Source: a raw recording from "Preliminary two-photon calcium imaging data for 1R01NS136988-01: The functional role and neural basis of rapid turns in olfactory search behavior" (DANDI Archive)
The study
GLNO neurons relay self-motion information through the paired noduli of the fly's central complex to the EPG compass neurons, which track heading. The authors image left and right GLNO neurons in tethered flying Drosophila during mechanical or visual stimulation simulating rotation at different speeds, to ask how mechanosensation contributes to estimating self-rotation during rapid turns (saccades).

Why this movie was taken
It is one session of many, with mechanosensory stimulation, in a 3-day-old female (UAS-GCaMP7f; UAS-tdTomato x R76E11-Gal4). The two noduli lie one above the other; which is the fly's left is not stated. Left panel: GCaMP7f, brighter with calcium. Right panel: tdTomato, an activity-independent reference, same field. Channels were assigned from their dynamics because the file's labels appear swapped. The clip covers 59.6 s of a longer session; 6 raw frames (about 13.1 per s) are averaged per frame, about 0.46 s each, so faster changes are blurred. Background was subtracted and the image smoothed; contrast is fixed but differs between panels. Motion and bleaching are uncorrected. Stimulus times, wing movements and scale are not given; the clip may be uneventful.

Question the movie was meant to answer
Does GLNO calcium in each nodulus change during mechanosensory stimulation in flight, and how do the two sides compare?

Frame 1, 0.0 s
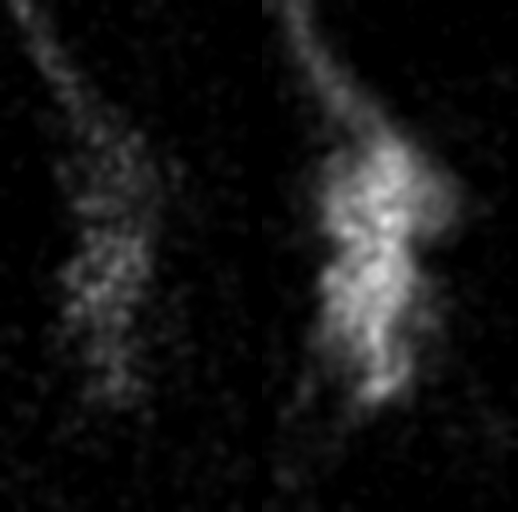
GLNO neurons carry self-rotation signals into the fly's compass. They collect input in the gall and lateral accessory lobe, then send axons to the noduli, a pair of small neuropils beneath the central body; each cell serves the nodulus on its own side (PMC6283239). In isolated brains, activating GLNO neurons inhibits the PEN neurons there (PMC6150698). In walking flies, PEN calcium flips between the noduli as the fly turns and helps shift the EPG bump (PMC5440168), so a left-right GLNO imbalance could restrain one PEN population and thereby encode turn direction and speed. The experiment asks whether mechanosensory stimulation during flight changes GLNO calcium, and whether the two sides respond differently.

The tdTomato reference shows GLNO arbors densely filling both noduli. A neurite bundle enters the upper nodulus, probably that side's own axons; a much fainter neurite leaves the far end of the lower one and may be its counterpart, mostly out of focus. GCaMP7f is dim in both, so calcium is probably modest. The lower nodulus has somewhat more GCaMP7f signal than the upper, while tdTomato is similar in both. That hints at higher calcium below, but unequal expression or focus could look the same, so I treat this as a provisional starting state.

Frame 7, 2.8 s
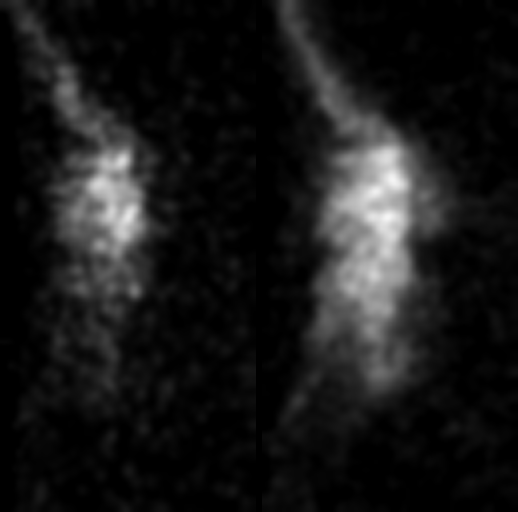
The two GLNO populations respond in sequence rather than together, as expected if each side prefers one rotation direction. Calcium rises abruptly in the lower nodulus at about 0.9 s and stays high through 1.4 s while the upper remains dim. The lower signal is falling by 1.8 s as the upper begins to rise, and by 2.3 s the imbalance has reversed and persists at 2.8 s. The neurite bundle entering the upper nodulus also brightens, so calcium probably rises in its axons as well as their terminals.

tdTomato remains strong in both noduli despite modest changes and a slight shift in tissue position, so movement alone cannot explain the swap. A reversing mechanical stimulus or successive opposite turn attempts could drive it; mutual inhibition might sharpen the handover. The lower fade probably combines reduced activity with the decay of calcium and GCaMP7f. The starting bias toward the lower nodulus is therefore not a fixed expression or focus difference alone.

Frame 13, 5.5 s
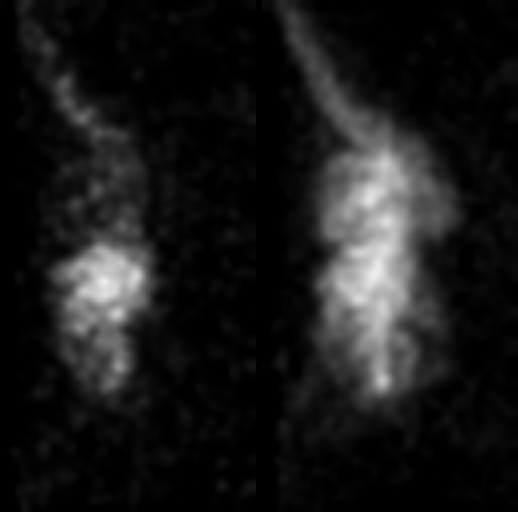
GLNO activity swings back to the lower nodulus, so the imbalance has now reversed twice and looks like alternating drive to the two sides rather than a single sequence. Calcium in the upper nodulus stays high through 3.7 s, then fades at 4.1 and 4.6 s while the lower is still dim. The lower nodulus rises only at 5.0 s and is strong by 5.5 s, when the upper has dropped further.

Because the upper fade starts before any visible lower rise, inhibition from the lower side is unlikely to have begun it, which weakens the mutual-inhibition idea for this handover. More probably, excitation to one population waned and an opposite rotation cue or turn attempt then recruited the other, with calcium clearance and GCaMP7f decay stretching the fade. The bundle entering the upper nodulus also dims, consistent with its axons supplying that side. tdTomato stays strong in both noduli despite a modest change in outline, so movement cannot explain the reversal. Two lower rises, about 4 s apart, do not establish a rhythm.

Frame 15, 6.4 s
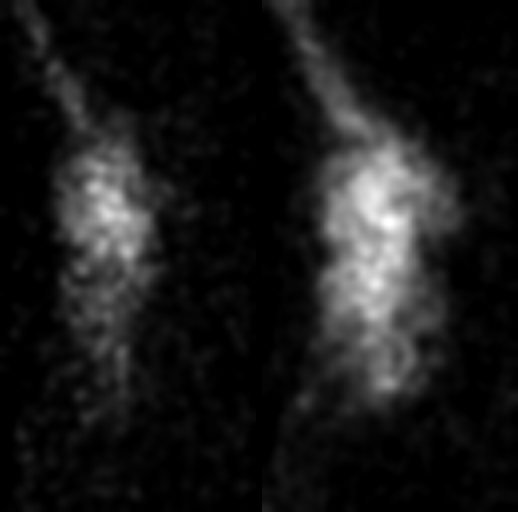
GLNO activity passes back to the upper nodulus, the third reversal, and this one is abrupt. The lower population still holds high calcium at 6.0 s with the upper dim. By 6.4 s the upper is bright and the lower has lost most of its signal. tdTomato remains strong in both, with changes too small to account for the swap.

Fall and rise occur within one averaging step, so their order is unresolved. This fits push-pull input that excites one side while withdrawing drive from the other, as a reversing rotation cue might; mutual inhibition, weakened by the previous handover, is possible again here. The steep lower drop also revises my last note: if the two sides clear calcium similarly, GCaMP7f decay alone is too quick to explain the slow upper fade, which more likely reflected gradually waning activity. The bundle brightens modestly with the upper nodulus, again suggesting that its axons supply that side.

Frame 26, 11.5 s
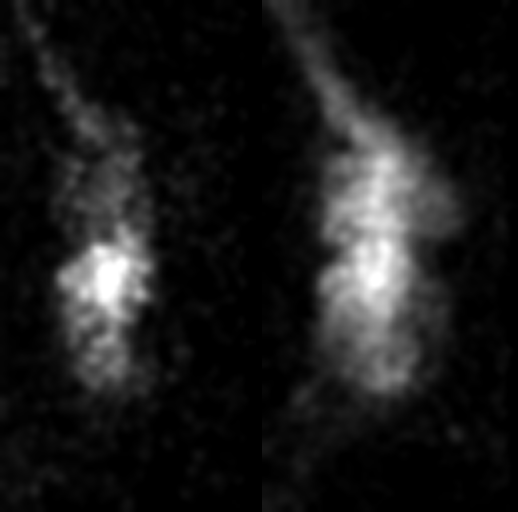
The GLNO populations fall quiet together, then respond again on alternating sides, so they have a low-activity state as well as left-right swings. Calcium stays high in the upper nodulus at 7.3 s, but by 8.3 s both sides are dim and remain so through 9.6 s, with at most a slight lower bias. Losing activity on one side therefore does not automatically release the other, which argues against a self-sustaining flip-flop. More likely, each population needs its own excitation, and that drive lapsed during a pause in stimulation, steadier flight or a stop in flight.

The upper nodulus responds moderately by 10.5 s. By 11.5 s it has dimmed while calcium surges in the lower, most strongly where tdTomato shows dense arbors. Modest tdTomato shifts cannot explain this swap. It fits opposite rotation cues or turn attempts, though inhibition could still sharpen it. The lower rises come at unequal intervals, about 4 and then 6 s, so a regular rhythm looks unlikely.

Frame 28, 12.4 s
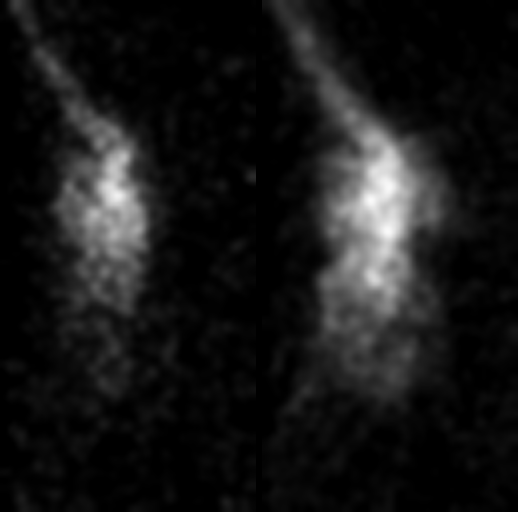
GLNO activity passes from the lower nodulus back to the upper in about a second, this time through an intermediate state. At 11.9 s the lower population has lost much of its calcium while the upper has risen, leaving the two roughly balanced. By 12.4 s the upper dominates and the lower keeps only a weak signal, mostly near the border between them. Excitation probably shifted from one side to the other as a rotation cue or turn attempt reversed. The balance need not mean true co-activation, because averaging and GCaMP7f decay could blend a rapid handover.

tdTomato also weakens in the lower nodulus and strengthens in the upper, so movement or a focus change probably exaggerates this swap and may have inflated the 11.5 s lower peak. It is unlikely to be the whole cause: GCaMP7f falls more steeply below, and the bundle brightens clearly while its tdTomato changes little, again linking these axons to the upper side.

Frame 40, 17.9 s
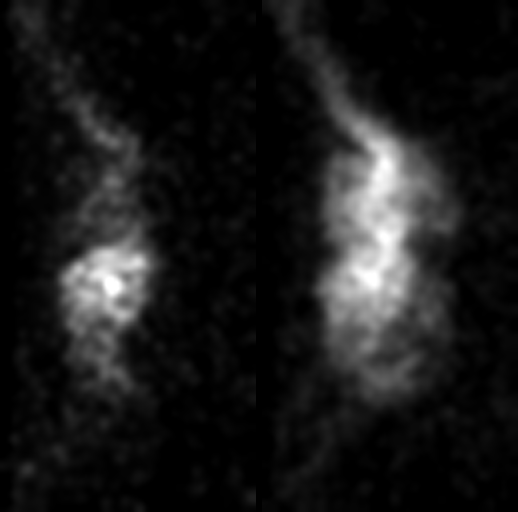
The GLNO populations pass the lead back and forth about once a second, with overlap mainly at the crossings. Calcium stays upper-dominated through 13.3 s, passes moderately to the lower nodulus by 14.2 s, then sinks on both sides by 15.1 s. At 16.0 s the lower side leads, but by 16.5 s the upper is strongly active and the lower weak. The upper lead eases at 17.0 s while the lower recovers, and the lower leads again by 17.4 s. The overlap at 16.0 and 17.0 s is therefore interrupted by a clear upper lead, so quickly reversing drive explains it at least as well as shared excitation.

By 17.9 s the lower population surges and the upper fades, as a strong cue or turn attempt favouring the lower side might cause. tdTomato dips in the lower nodulus at 16.5 s, so movement deepens that fall. From 17.0 to 17.9 s, however, lower tdTomato rises by about a fifth while GCaMP7f nearly doubles, too little to explain that surge. The surge is strongest near the border, where tdTomato is also dense, so arbor density may set its location. The bundle again dims with the upper nodulus.

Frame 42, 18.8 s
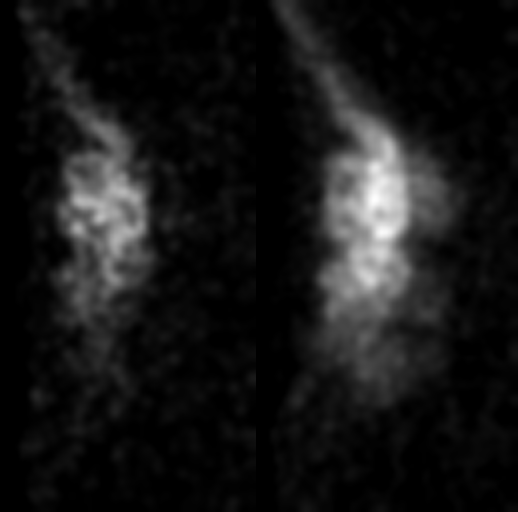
The lower GLNO population sustains its surge for nearly a second, then gives way to the upper. At 18.3 s calcium in the lower nodulus is slightly higher still, while the upper has faded further. By 18.8 s the lower has lost most of its signal and the upper is moderately bright. The steep lower fall suggests that its drive ended quickly rather than waning, as when a rotation cue or turn attempt stops or reverses. The upper response is weaker than the surge it replaces, so successive swings need not be equal in strength.

The brightest lower spot appears in tdTomato at 18.3 s and weakens in both reporters by 18.8 s. This supports a contribution from arbor density, but movement or focus probably deepened the fall. It cannot explain the full swap: lower GCaMP7f falls by about three fifths and lower tdTomato by about a quarter, while upper GCaMP7f more than doubles with almost no tdTomato change. The bundle also brightens, but its tdTomato rises somewhat too, so it is weaker evidence here. Residual lower signal could be weak drive or GCaMP7f decay.

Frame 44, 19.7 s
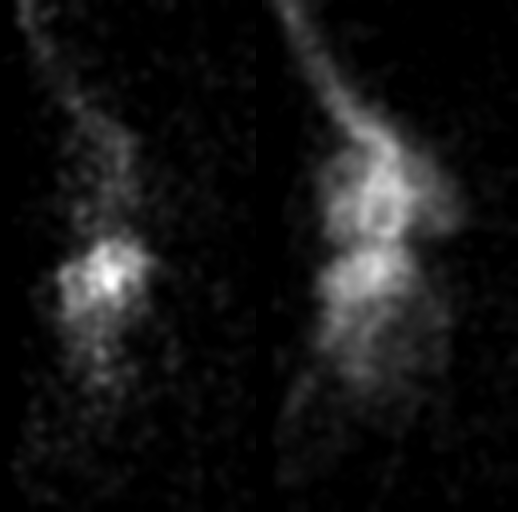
GLNO activity swings straight back to the lower nodulus, making the upper response at 18.8 s a short interruption of lower-side dominance. Lower calcium is already strong by 19.3 s, while the upper is only partly faded; by 19.7 s the lower stays high and the upper is nearly quiet. This fast recruitment with a slower loss differs from the handover near 5 s, where the upper faded first. Excitation of the lower side probably returned as the upper drive ended, with GCaMP7f decay prolonging the fade, though inhibition of the upper population could also contribute. A brief turn attempt or rotation cue, reversed within about a second, would fit.

tdTomato dims in the upper nodulus by 19.7 s, so movement or focus probably exaggerates that fade. It changes little in the lower, however, and the bundle loses GCaMP7f while keeping its tdTomato, again tracking the upper side. Lower calcium remains concentrated near the border, where arbors are densest.

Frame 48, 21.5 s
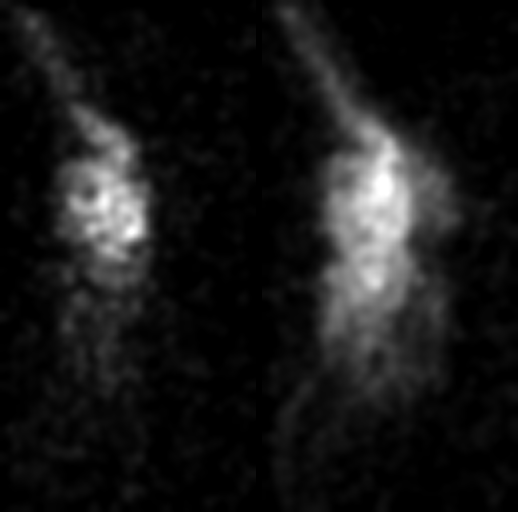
The GLNO populations move from lower-side dominance through a shared, moderate state before activity commits abruptly to the upper side. Lower calcium drops by 20.2 s while the upper nodulus begins to recover. The two are near balance at 20.6 and 21.1 s, then the upper brightens strongly and the lower returns to a low level by 21.5 s.

The balance holds across two successive averaged frames, slightly longer than one blended handover should last, so both sides may receive some drive together. Weak or conflicting rotation cues might produce it, although alternation faster than the averaging could look the same. The final step probably reflects a stronger cue or turn attempt favouring the upper side, with drive withdrawn from the lower or inhibition sharpening the contrast.

tdTomato recovers in the upper nodulus between 20.2 and 21.1 s but does not rise further at 21.5 s, so the final upper surge is not a movement effect; a modest lower tdTomato fall may deepen the contrast slightly. The bundle gains GCaMP7f while its tdTomato stays level, supporting a real calcium increase on the upper side.

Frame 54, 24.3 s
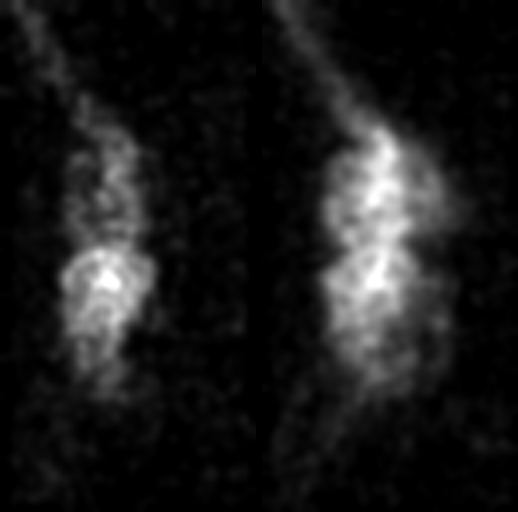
The upper GLNO population sustains its activity, dips briefly, then recovers before the lower population takes over. Upper calcium stays high through 22.9 s, loses about a quarter of its signal at 23.4 s while the lower stays dim, and is back by 23.8 s. The lower side does not surge during this partial lapse, so alternation is not obligatory. A brief weakening of the drive, or a second cue or turn attempt in the same direction, could explain the dip.

By 24.3 s the lower population surges and the upper loses about half of its activity within one averaging step, as a reversing cue might cause, perhaps helped by inhibition. tdTomato barely changes during the dip and recovery. It strengthens in the lower nodulus near the border at 24.3 s, but modestly and in proportion to calcium, as GCaMP7f light leaking into that channel would also produce, so this rise need not mean that movement inflates the peak. The upper loses GCaMP7f while keeping strong tdTomato. The upper nodulus and its bundle retain some calcium signal, probably residual GCaMP7f or weak upper drive.

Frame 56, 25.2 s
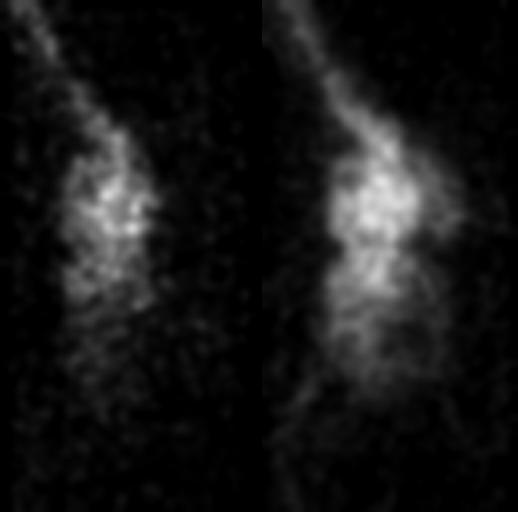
The lower GLNO population holds its surge for about half a second longer, then loses most of its activity as the upper is recruited moderately. At 24.8 s lower calcium is still high, especially in the dense arbors near the border, while the upper has faded further. By 25.2 s the upper leads and the lower keeps a modest signal. This closely repeats the 17.9 to 18.8 s sequence, as a recurring rotation cue or turn attempt that ends quickly and reverses could produce.

tdTomato also dims in the lower nodulus by 25.2 s and its bright spot fades, so movement or focus probably exaggerates the fall. Upper tdTomato does not rise, however, so the upper calcium gain is probably real.

The four strongest lower surges, near 5.5, 11.5, 17.9 and 24.3 s, are 6 to 6.5 s apart, which could suggest a periodic drive. But clear lower rises near 0.9, 14.2, 16.0 and 19.3 s fall outside that spacing, so choosing only the strongest surges may create the pattern.

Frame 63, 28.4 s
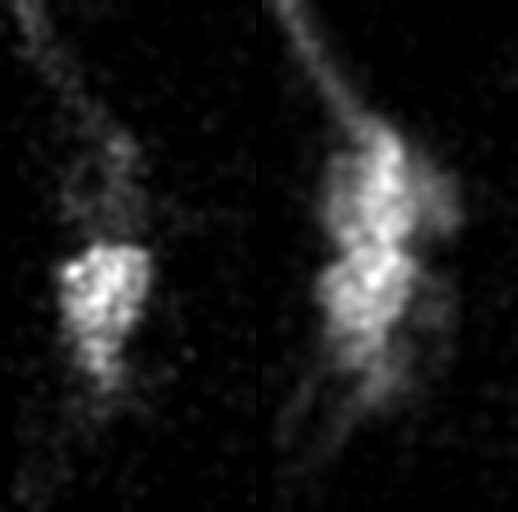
The GLNO populations trade dominance in two stages: upper activity falls first, then the lower is recruited sharply. Calcium stays high in the upper nodulus from 25.7 through 27.0 s, then drops by 27.5 s to a moderate level close to the lower's. The lower takes a modest lead at 28.0 s and surges by 28.4 s, when the upper is nearly quiet. Most of the upper loss precedes the surge, so loss of excitation probably began the handover, as near 4 s; inhibition could still have removed the remainder. A strengthening rotation cue or turn attempt favouring the lower side would fit.

The surge stops abruptly at the border, suggesting the two populations' arbors overlap little, as expected if each GLNO cell supplies only its own side. tdTomato strengthens modestly in the lower nodulus, far less than GCaMP7f, and the bundle again loses calcium signal with the upper side.

This surge comes only about 4 s after the one at 24.3 s, which argues against a regular 6 to 6.5 s drive.

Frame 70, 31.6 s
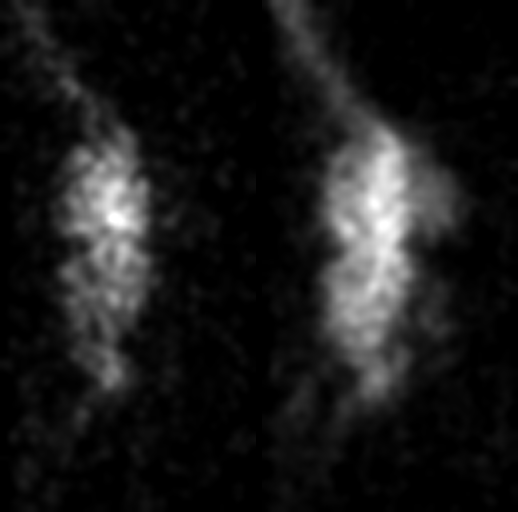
The lower GLNO population is recruited strongly twice in quick succession, so its drive can return before the upper side clearly takes over. Lower calcium stays high at 28.9 s and has partly fallen by 29.3 s while the upper is still nearly quiet, so upper recruitment is not needed to start the lower's decline. Both sides are modest and near balance at 30.3 s. The lower then surges again at 30.7 s to a similar level and holds through 31.2 s, suggesting little adaptation, while the upper falls back to near quiet. Two cues or turn attempts in the same direction could explain this.

By 31.6 s the upper leads and the lower keeps a moderate signal, from GCaMP7f decay, weak drive or both. tdTomato changes in step on both sides but far less than GCaMP7f, so movement cannot account for the swap.

The two surges begin only about 2.3 s apart, further weakening a fixed 6 to 6.5 s rhythm. Several lower surges nevertheless last about half a second to a second and a half, as brief bouts of drive might produce.

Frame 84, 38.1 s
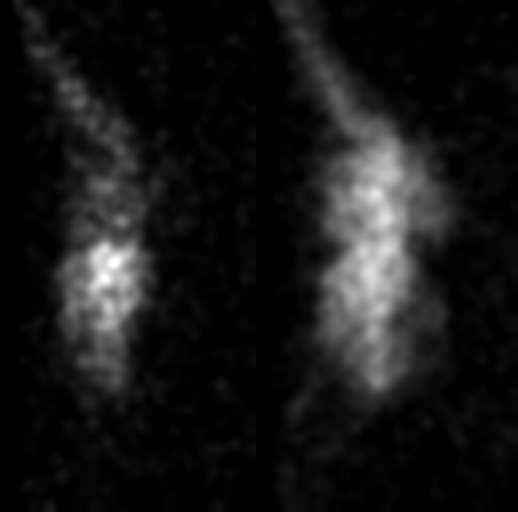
The GLNO populations exchange the lead twice within about two seconds, passing through states in which both are active. Calcium stays concentrated in the upper nodulus from 32.6 through 33.5 s. By 33.9 s the lower is bright while the upper is still substantial; at 34.4 s the lower surges and the upper is partly faded. At 34.8 s the upper recovers while the lower remains strong, and by 35.3 s the upper surges to one of its highest levels as the lower collapses. The joint activity therefore surrounds a brief lower surge. GCaMP7f decay, with a half-time near 0.28 s in other fly neurons (PMC10060165), and averaging could blend quick opposite cues, although the upper never falls to its quiet level, so some shared drive remains possible.

The upper side keeps a moderate lead from 35.8 through 37.6 s. The lower then surges by 38.1 s as the upper loses about half of its signal, as an opposite cue or turn attempt might cause. tdTomato changes too little at 38.1 s to explain this swap.

The bundle keeps visible GCaMP7f signal at 38.1 s as the upper nodulus dims. Calcium probably clears more slowly from these axons than from their terminals.

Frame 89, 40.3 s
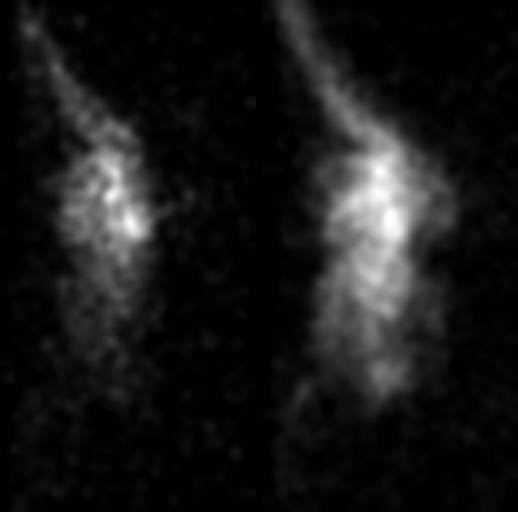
The lower GLNO population peaks and then hands dominance to the upper gradually, losing activity before its partner gains any. Lower calcium climbs slightly further at 38.5 s, then falls clearly by 39.0 s while the upper nodulus is still nearly quiet. Both are modest and near balance at 39.4 s; the upper leads by 39.9 s and strengthens by 40.3 s, leaving weak lower signal. As near 29 s, upper recruitment is not needed to start the lower's decline. Probably a brief rotation cue or turn attempt ended, and an opposite one then built up; inhibition could still deepen the later lower loss.

tdTomato is fairly steady through 39.4 s, supporting a real lower fall. Its small opposite changes by 40.3 s are in proportion to calcium on each side, so they are no clear sign of movement.

The bundle's GCaMP7f signal is already dropping at 38.5 s while the lower nodulus is still rising, reaches its minimum at 39.0 s and recovers with the upper side. That fits axons of the upper side clearing residual calcium, not lower-side axons.

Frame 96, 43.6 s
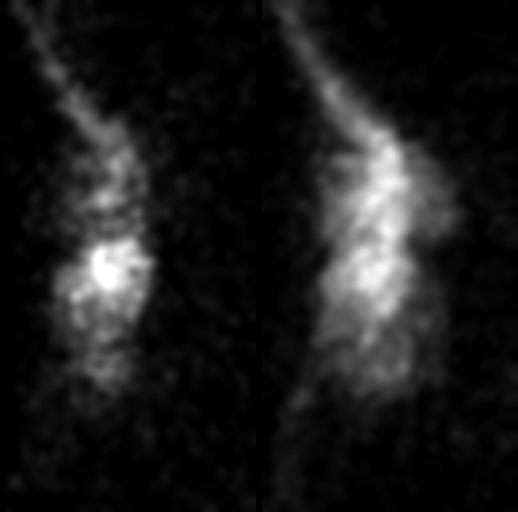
The upper GLNO population partly lapses, both sides then recover together, and activity commits sharply to the lower side. Upper calcium stays high through 41.3 s and falls by 42.2 s to a modest level above full quiet, while the lower stays at rest; waning upper drive again does not immediately release the lower. Both rise to near balance at 42.6 s, and the upper strengthens to a clear lead at 43.1 s while the lower stays moderate. This fits shared excitation, though rapid alternation could look the same. By 43.6 s the lower surges and the upper loses about half of its signal, as a strong opposite cue or turn attempt might cause.

tdTomato brightens near the lower border at 43.6 s, but in proportion to the calcium rise and far less than it, so movement does not explain the peak. The bundle keeps its calcium signal at 42.2 s while the upper nodulus fades, as expected if its axons clear calcium more slowly than the terminals.

This surge begins about 5.5 s after the one at 38.1 s. Intervals between strong lower surges have ranged from about 2 to more than 6 s, so no fixed period is evident.

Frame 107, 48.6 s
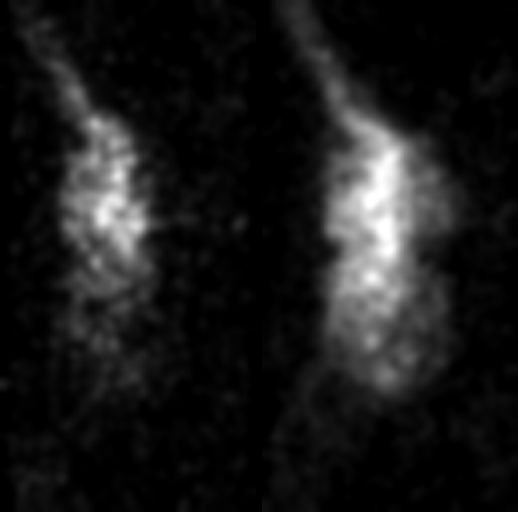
The lower GLNO population stays strongly active for about 3 s, far longer than the brief bouts so far, before both sides become active and the upper takes over. Lower calcium peaks at 44.0 s, eases to a still-high level by 45.4 s and strengthens again at 45.8 and 46.3 s, while the upper nodulus fades to near quiet. A prolonged rotation cue, or repeated turn attempts in one direction, could sustain this drive. By 46.8 s the lower has dropped sharply with the upper only beginning to rise, so the lower again declines before its partner is clearly recruited.

Both are then moderate at 47.2 s, both rise with a lower lead at 47.7 s, and the upper is high with the lower still moderate at 48.1 s. Because both sides rise together at 47.7 s, shared excitation is likely, although alternation within the averaging could contribute. By 48.6 s the upper leads alone. tdTomato changes with calcium on each side but much less.

The bundle's GCaMP7f signal is faint during the strong lower response at 45.8 s and recovers with the upper side, while its tdTomato persists. This supports axons that serve mainly the upper side.

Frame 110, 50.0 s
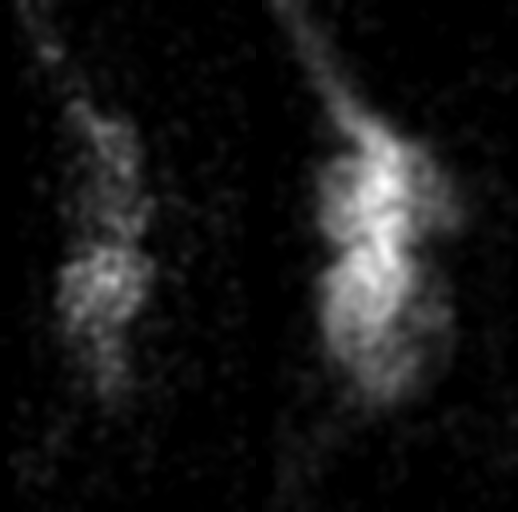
The GLNO populations hand dominance from the upper to the lower nodulus by upper withdrawal first and lower recruitment second. Upper calcium is still high at 49.1 s with the lower at rest. By 49.5 s the upper has lost about half of its activity, while the lower has barely risen above its resting level, so the two look similar without shared excitation. By 50.0 s the lower leads moderately and the upper is dim. As near 4 s, the upper loss begins before clear lower recruitment, so its drive probably waned or ended before an opposite rotation cue or turn attempt took over; inhibition could still have removed the remainder.

tdTomato weakens somewhat in the upper nodulus by 50.0 s, too little to explain the swap. The bundle again loses GCaMP7f with the upper side, again supporting axons that serve mainly that nodulus.

This lower response is only moderate, and it follows a lower rise at 47.7 s by about 2 s, so it does not support a regular spacing.

